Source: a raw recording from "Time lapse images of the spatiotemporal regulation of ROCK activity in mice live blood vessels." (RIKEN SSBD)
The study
Subcutaneous arterioles of living mice were imaged by two-photon microscopy before and after focal laser ablation. Mice expressed FRET biosensors for ROCK, ERK or PKA, or a calcium sensor in smooth muscle; some received fasudil, hexamethonium, atropine or PBS.

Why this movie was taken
It is one of several ROCK-sensor recordings from PBS-injected (vehicle control) mice, for comparison with drug-treated ones. Top: grey, total sensor fluorescence (structure, not activity); blue, second-harmonic signal of collagen or striated muscle (inferred). Bottom: FRET/CFP ratio over its baseline median, blue 0.8 through green 1.05 to red 1.3 (higher = more ROCK activity); weak signal dimmed, saturated pixels grey. One optical plane, 145 x 36 µm, 0.284 µm/pixel; 38 frames, 5.01 s apart, 0 to 186 s. Frames 1-10 are baseline; 11-13 are black (no images). Ablation is inferred to fall in this pause and was not filmed; its position is not given. Imaging resumes at frame 14 (66 s). The sensor is not specific to smooth muscle. The ratio is uncalibrated and unreliable in burned tissue and flowing blood; focus or plane changes can shift it several percent. No motion correction.

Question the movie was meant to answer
Do vessel shape and the ROCK sensor ratio differ before and after focal laser ablation in a vehicle-treated mouse, and if so where and when?

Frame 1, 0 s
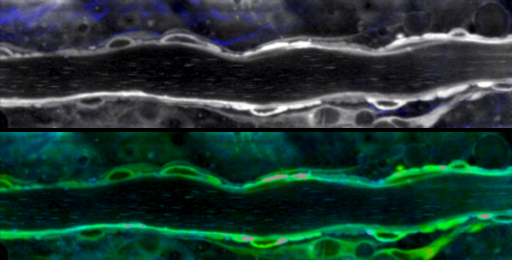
This is a subcutaneous arteriole in a living mouse, cut lengthwise by the optical plane. Endothelium lines the lumen and smooth muscle wraps it, setting its width and so the flow and resistance. From other work, calcium activates myosin light-chain kinase to start contraction, while RhoA-activated ROCK inhibits myosin phosphatase, so tone is sustained at a given calcium level [PMC12650322, PMC8304034]. Focal laser injury will test whether the wall contracts and whether ROCK activity rises with it, here with only vehicle on board.

At present the vessel is open and perfused: the lumen is roughly 11-15 µm wide, varying gently along its length, and short streaks in it are probably blood cells sweeping past during the line scan. The gently undulating wall shows no focal constriction. Oval profiles bulging outward have bright rims and dark cores, probably mural or perivascular cells whose nuclei exclude the sensor. Outside lie collagen and rounded, dark-centred profiles that may be fat cells or small vessels.

The ROCK ratio sits near baseline throughout the wall, with modest patchiness and no hot spot. It is slightly higher in a perivascular strand beside the vessel. The brightest wall segments saturate and cannot be read; their brightness reflects sensor amount, not activity.

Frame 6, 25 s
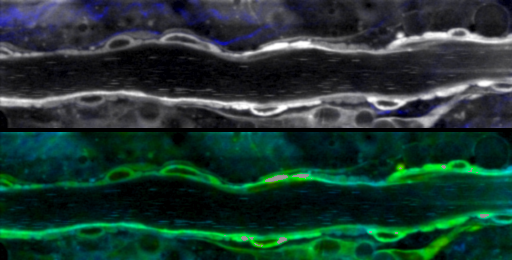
The arteriole is holding steady tone: over 25 s neither wall moves inward in a sustained way, and the lumen stays about 11-15 µm wide, with the same bends and the same mural cells in the same places. Fresh streaks in the lumen in every frame suggest that blood keeps flowing. There is no spontaneous vasomotion on this timescale, though slower cycles could be missed.

The ROCK ratio is equally flat. The wall and the cells bulging from it stay near baseline, and the perivascular strand remains slightly higher. A small rounded body on the outer wall, possibly a perivascular cell, reads a little higher toward the end, but it is too small and bright to separate from noise or a slight focus shift. Constant width with a constant ratio fits a balance between myosin kinase and phosphatase activity, although the sensor does not measure either directly. This gives a quiet baseline, so a later change larger than this flicker would stand out.

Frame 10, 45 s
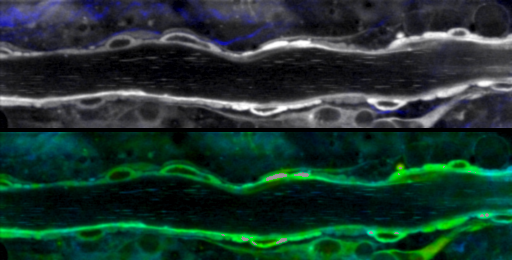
The arteriole keeps its resting tone through the last baseline image. Both walls hold their bends, the mural cells stay in place, and new streaks in the lumen fit continued blood flow. The lumen is about 11-16 µm wide, broadest in the middle stretch. Small wobbles of the wall and slight changes in how mural cells are cut are probably breathing or pulse motion, because the two sides do not close in together.

ROCK activity reported by the sensor also stays near baseline along the wall. The small body on the outer wall alternates between higher and lower readings from frame to frame, so its earlier rise was flicker rather than activation. The perivascular strand remains slightly high and perhaps edges up, but within what a focus shift could produce. The smooth muscle thus enters the injury with stable width and no rising ROCK trend, although 45 s cannot exclude slower vasomotion.

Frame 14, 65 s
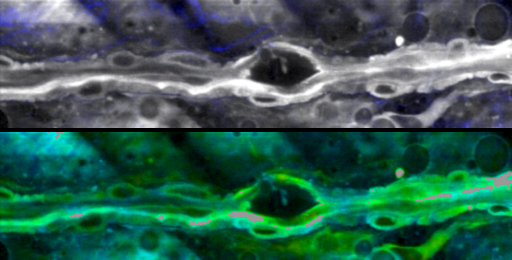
The arteriole has constricted hard across the unfilmed gap, probably in response to the ablation. Recognisable mural cells on opposite walls have each moved inward by about 3-6 µm, and the thickened wall now fills nearly the whole lumen. A modest plane shift exposes new surroundings, but it would not draw both sides inward. The vessel stays open only in a lens-shaped pocket about 20 µm long and 11 µm wide, where flow streaks have given way to a still-looking fragment, so flow has probably stopped. The smooth muscle bordering the pocket may be damaged and unable to close, making this a candidate injury site, though the ablation position is unknown.

The ROCK ratio has not risen along the closed wall: it is near or slightly below baseline, with higher patches mainly on the pocket's rim, where saturation and possible burning limit interpretation. Fast closure without a broad ROCK rise suggests calcium-driven contraction, which this sensor cannot test.

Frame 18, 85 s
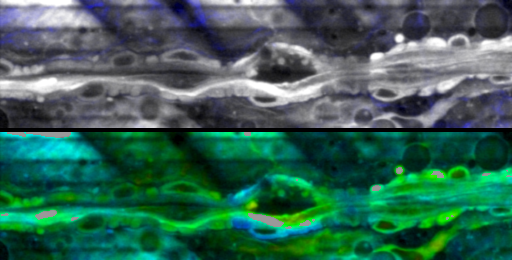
The arteriole stays closed, but its muscle seems to pass its tightest point. Opposing mural cells of the narrower flank lie closest, about 8 µm apart, until 80 s and then begin to separate. On the broad side, opposing cells move apart from about 12 to 15 µm between 75 and 85 s although the wall still fills the lumen. Tone may be starting to slacken, or a slight plane shift may contribute. Flanking the pocket, the outer wall has become scalloped, as circumferential muscle cells look when shortened and thick. Several bulging cells on the broad side now read modestly above baseline, a possible gradual ROCK rise after closure that could help sustain it.

The pocket shrinks in two ways. The lining opposite its damaged rim bows inward by about 3 µm, mostly by 70 s, and its length falls by about 2 µm. Granular and rounded material then builds up on its rim and inside, probably platelets, blood cells or blebbing endothelium, which fits stalled flow.

Within the pocket's wall, the layers diverge: the outer mural cells and one shoulder fall progressively to about 10% below baseline, while the inner lining and a small body at the pocket's corner rise. The sharp, lasting boundary suggests cell-specific responses. Because this is the candidate injury site, the drop may reflect damaged cells or altered sensor rather than ROCK inactivation, and saturation hides part of the lining.

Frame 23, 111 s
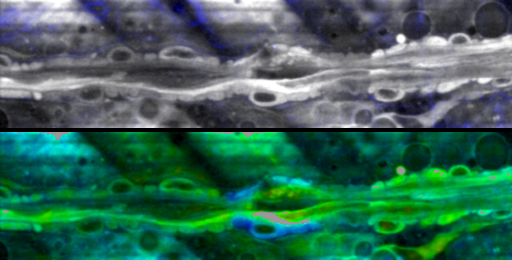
The pocket is filling from one side rather than being squeezed shut. Discrete rounded bodies on its rim crowd into a granular mass, leaving a slit about 3-4 µm high where some 9 µm was open, while the outer contour sinks only about 1 µm. The mass rises clearly above baseline. This fits platelets plugging an injured wall or endothelium swelling and blebbing, processes ROCK drives in other systems, but the sensor cannot identify the cells.

The layers keep diverging: outer mural cells around the pocket fall further below baseline, making this the strongest candidate for the injury site.

On the narrower flank, the lumen gradually reappears as a dark lens, and opposing mural cells separate by about 2 µm more, while those on the broad side stay put. This extends the slight loosening seen by 85 s, so the muscle there may be relaxing, or the plane may have moved nearer the vessel's midline. The inner lining there, probably endothelium, rises modestly along its length, as does the broad shoulder; some surrounding tissue drifts up too, so part may be optical.

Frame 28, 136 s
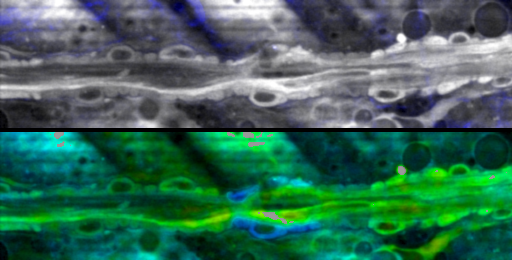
The pocket is almost sealed: the granular mass and opposing lining now leave a slit roughly 2 µm high, while the outer contour barely moves. The mass's separate bodies blend together and its raised ratio eases toward baseline, as if an active build-up phase is giving way to packing, though platelets and swollen endothelium remain indistinguishable.

The higher ROCK reading is now clearer in the inner lining. The lining rises just beyond the pocket on the narrower flank, and receding saturation within the pocket uncovers values above baseline. The adjoining outer mural cells stay far below, so the sharp divide between layers persists.

On the narrower flank, opposing mural cells stay about the same distance apart, so continued relaxation is not supported. A small projection remains fixed to the lining, probably an attached blood cell or bulging endothelium. On the broad side, a thin dark slit becomes clearer while the wall's ratio rises modestly. ROCK-supported tone is plausible there, but a small focus shift could contribute to both.

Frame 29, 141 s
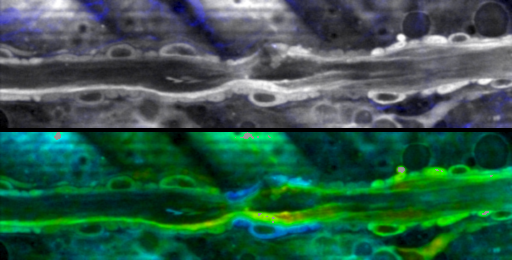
The arteriole reopens abruptly, after being nearly closed for over a minute. Within one 5 s step, opposing mural cells on the narrower flank separate by roughly 1-2 µm, the lumen clears there and along the broad side, and the pocket gapes from about 2 to 5-6 µm. Surrounding fat-like profiles hardly change, so a plane shift is unlikely to explain it all. So sudden and widespread an opening suggests that blood pressure has forced apart a wall whose grip was weakening. The projection on the lining has gone and a streaked body now lies nearer the injury, probably a blood cell moving again, though through-flow is unproven because the walls still meet at the throat beside the pocket.

The inner lining stays above baseline as it is stretched, and the outer mural cells there stay far below. Opening without a clear ROCK fall favours passive distension or falling calcium. The granular mass yields readily as the pocket gapes, so it was not a firm plug.

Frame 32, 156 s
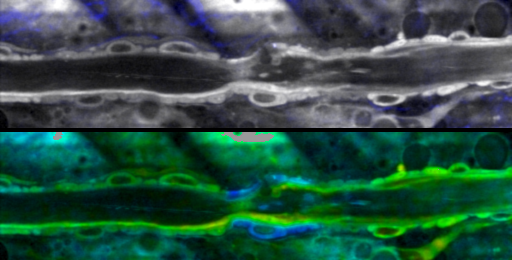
The arteriole keeps relaxing, more gradually than in its sudden opening, and blood is probably flowing again. On the narrower flank the lumen widens from about 8 to 10 µm, roughly three-quarters of its resting width, as the lining smooths. On the broad side, folded wall draws back and the slit becomes a continuous lumen joined to the pocket. Fine streaks appear on both sides of the injury, suggesting restored through-flow. The throat widens to nearly 6 µm but stays hazy, probably because wall or adherent material still lies in the plane.

The granular mass shrinks to a small knob on the damaged rim while bright fragments appear in the pocket and beyond. These could be shed platelets or cell debris, or simply passing blood cells.

A nucleated mural cell beside the pocket, one of those reading far below baseline, is losing its dark core: the core brightens from about a fifth to a third of the rim, while nuclei elsewhere in the wall stay dark. Sensor is probably leaking into the nucleus of a dying cell, though a slight tilt of that cell could contribute.

The inner lining beside the pocket eases slightly but remains about 10% above its resting value. Substantial widening without a clear ROCK fall in the flank walls still favours falling calcium or pressure distension over ROCK shutdown.

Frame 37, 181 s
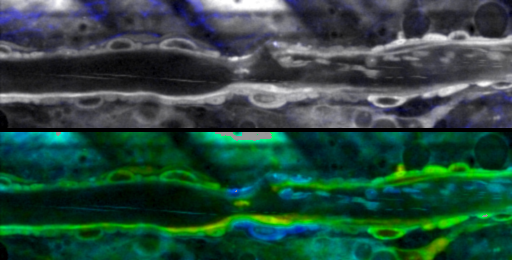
Blood flow through the injured arteriole is now well supported, while its widening is slowing. On the narrower flank the lumen gains about 1 µm, all of it by about 171 s, and then holds. The throat stays narrower than the flanks but clears, and fast dashed streaks appear on both sides of it, including just beside it along the intact wall.

Sensor-bearing bodies a few µm across gather only beyond the throat. At first they are scattered near the pocket, then at 176 s they crowd along the injured-side wall and string out down the broad side. They are probably platelets or leukocytes, slowed in the sheltered flow beyond a narrowing, which would make the narrower flank upstream. Their low ratio is unreliable in motion. A small body in the throat, faint at 166 s and distinct from 171 s, reads high and may be an adherent, activated platelet or endothelial fragment.

The layered ROCK pattern persists: the lining opposite the damaged rim stays raised and its outer mural cells stay far below baseline, so reperfusion has not reset either. The nucleated cell among those outer cells loses more contrast, its core reaching about half the rim's brightness, which fits injury that continues after flow returns.

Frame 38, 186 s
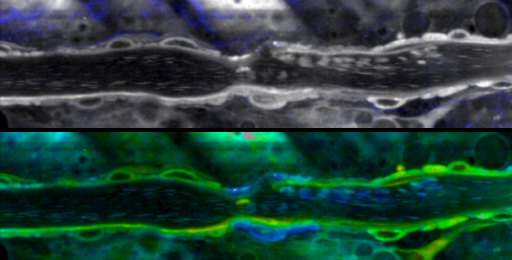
The reopened arteriole now carries fuller flow and widens a little more. Many short streaks span the narrower flank, where the previous frame showed mainly one long trace, so more blood cells are probably crossing per scan. Both flanks and the throat each widen by about 1 µm in this step, bringing the flanks close to resting width, while the throat remains the narrowest point at about 7 µm. Higher pressure behind the fuller flow could stretch the wall, although one frame cannot separate lasting relaxation from a pulse.

Beyond the throat, rounded bodies about 2-4 µm across line up along the injured-side wall for some 45 µm, while fine streaks fill the rest of the lumen. This still fits platelets or leukocytes moving slowly near the wall downstream of the damage, although slow transit and adhesion cannot be separated in one frame. The body in the throat stays put and reads high.

The lining opposite the damaged rim eases slightly but remains above baseline, and its outer mural cells stay far below. The nucleus of one of those cells has almost lost its dark contrast. So, as the recording ends, the width has largely recovered while a local ROCK-ratio difference persists, and in those outer cells it probably reflects injury or altered sensor rather than ROCK inactivation.

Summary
Smooth muscle sets the arteriole's width. Calcium starts contraction, and ROCK is known to sustain it by inhibiting myosin phosphatase [PMC12650322]. From 0 to 45 s the vessel held an open, perfused lumen of about 11-16 µm with a flat ROCK ratio. By 65 s, after the unfilmed gap, both flanks had closed almost completely, leaving a pocket about 11 µm wide at the probable injury, where damaged muscle perhaps could not shorten. Mural cells lay closest at 65-80 s, then drew slightly apart without reopening the vessel. From 85 to 136 s granular material filled the pocket, and the ratio diverged: the inner lining rose while adjoining outer mural cells fell far below baseline. The early loosening stalled, then at 141 s the vessel reopened within one 5 s step, probably as pressure overcame weakening tone. The flanks reached about three-quarters of resting width at 156 s and nearly all of it at 186 s, with flow streaks restored, but the throat beside the injury stayed narrow. From about 141 s one low-ratio mural cell progressively lost its dark nucleus, and the local ratio pattern persisted.

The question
The movie answers partly. Shape clearly differs: the vessel is open at 0-45 s, closed along its flanks at 65 s, and largely recovered by 166-186 s except at the throat. The ratio differs mainly near the injury. At 65 s the closed wall shows no broad rise; by 85-111 s the lining and some mural cells read modestly higher, and outer mural cells around the pocket read much lower, through 186 s. ROCK therefore did not visibly lead the constriction, though the missing 15-20 s could hide a brief rise. The low-ratio cells probably mark the ablation, because in a control recording of this dataset with a saved target (Fig2E_control_191212_6b) low-ratio tissue surrounds that target. Plane shift, saturation and burned tissue limit the ratio, and one vehicle vessel cannot show a drug effect; another vehicle vessel (Fig4C_ROCK_PBS_200617) stays partly closed to its end.

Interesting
1. Adjacent wall layers diverge, with the lining about 10% high and outer mural cells more than 10% low (85-186 s), and the nucleus of one low-ratio cell fills with sensor (141-186 s) while other wall nuclei stay dark. Dying muscle with altered sensor is the likelier reading for the low layer; the lining's rise could be a genuine ROCK response. The pattern is clear; its cause is uncertain. Test with cell-type-specific sensors, a phosphorylation-dead sensor and a viability dye.

2. Reopening is abrupt (136-141 s) without a clear ROCK fall in the flanks, after a slight loosening that began around 80 s. Falling calcium or pressure distension could explain it. I am fairly confident of the event, not the mechanism. Test with simultaneous calcium imaging and upstream pressure control, and ask whether fasudil brings reopening forward.

3. Low-ratio bodies line the injured-side wall beyond the throat (176-186 s), while one body held in the throat reads high from about 171 s. They may be platelets or leukocytes slowed by sheltered flow, with ROCK activated on adhesion. Their presence is clear, but identity is a guess and ratios in moving cells are unreliable. Test with platelet and leukocyte labels, faster imaging and platelet depletion.

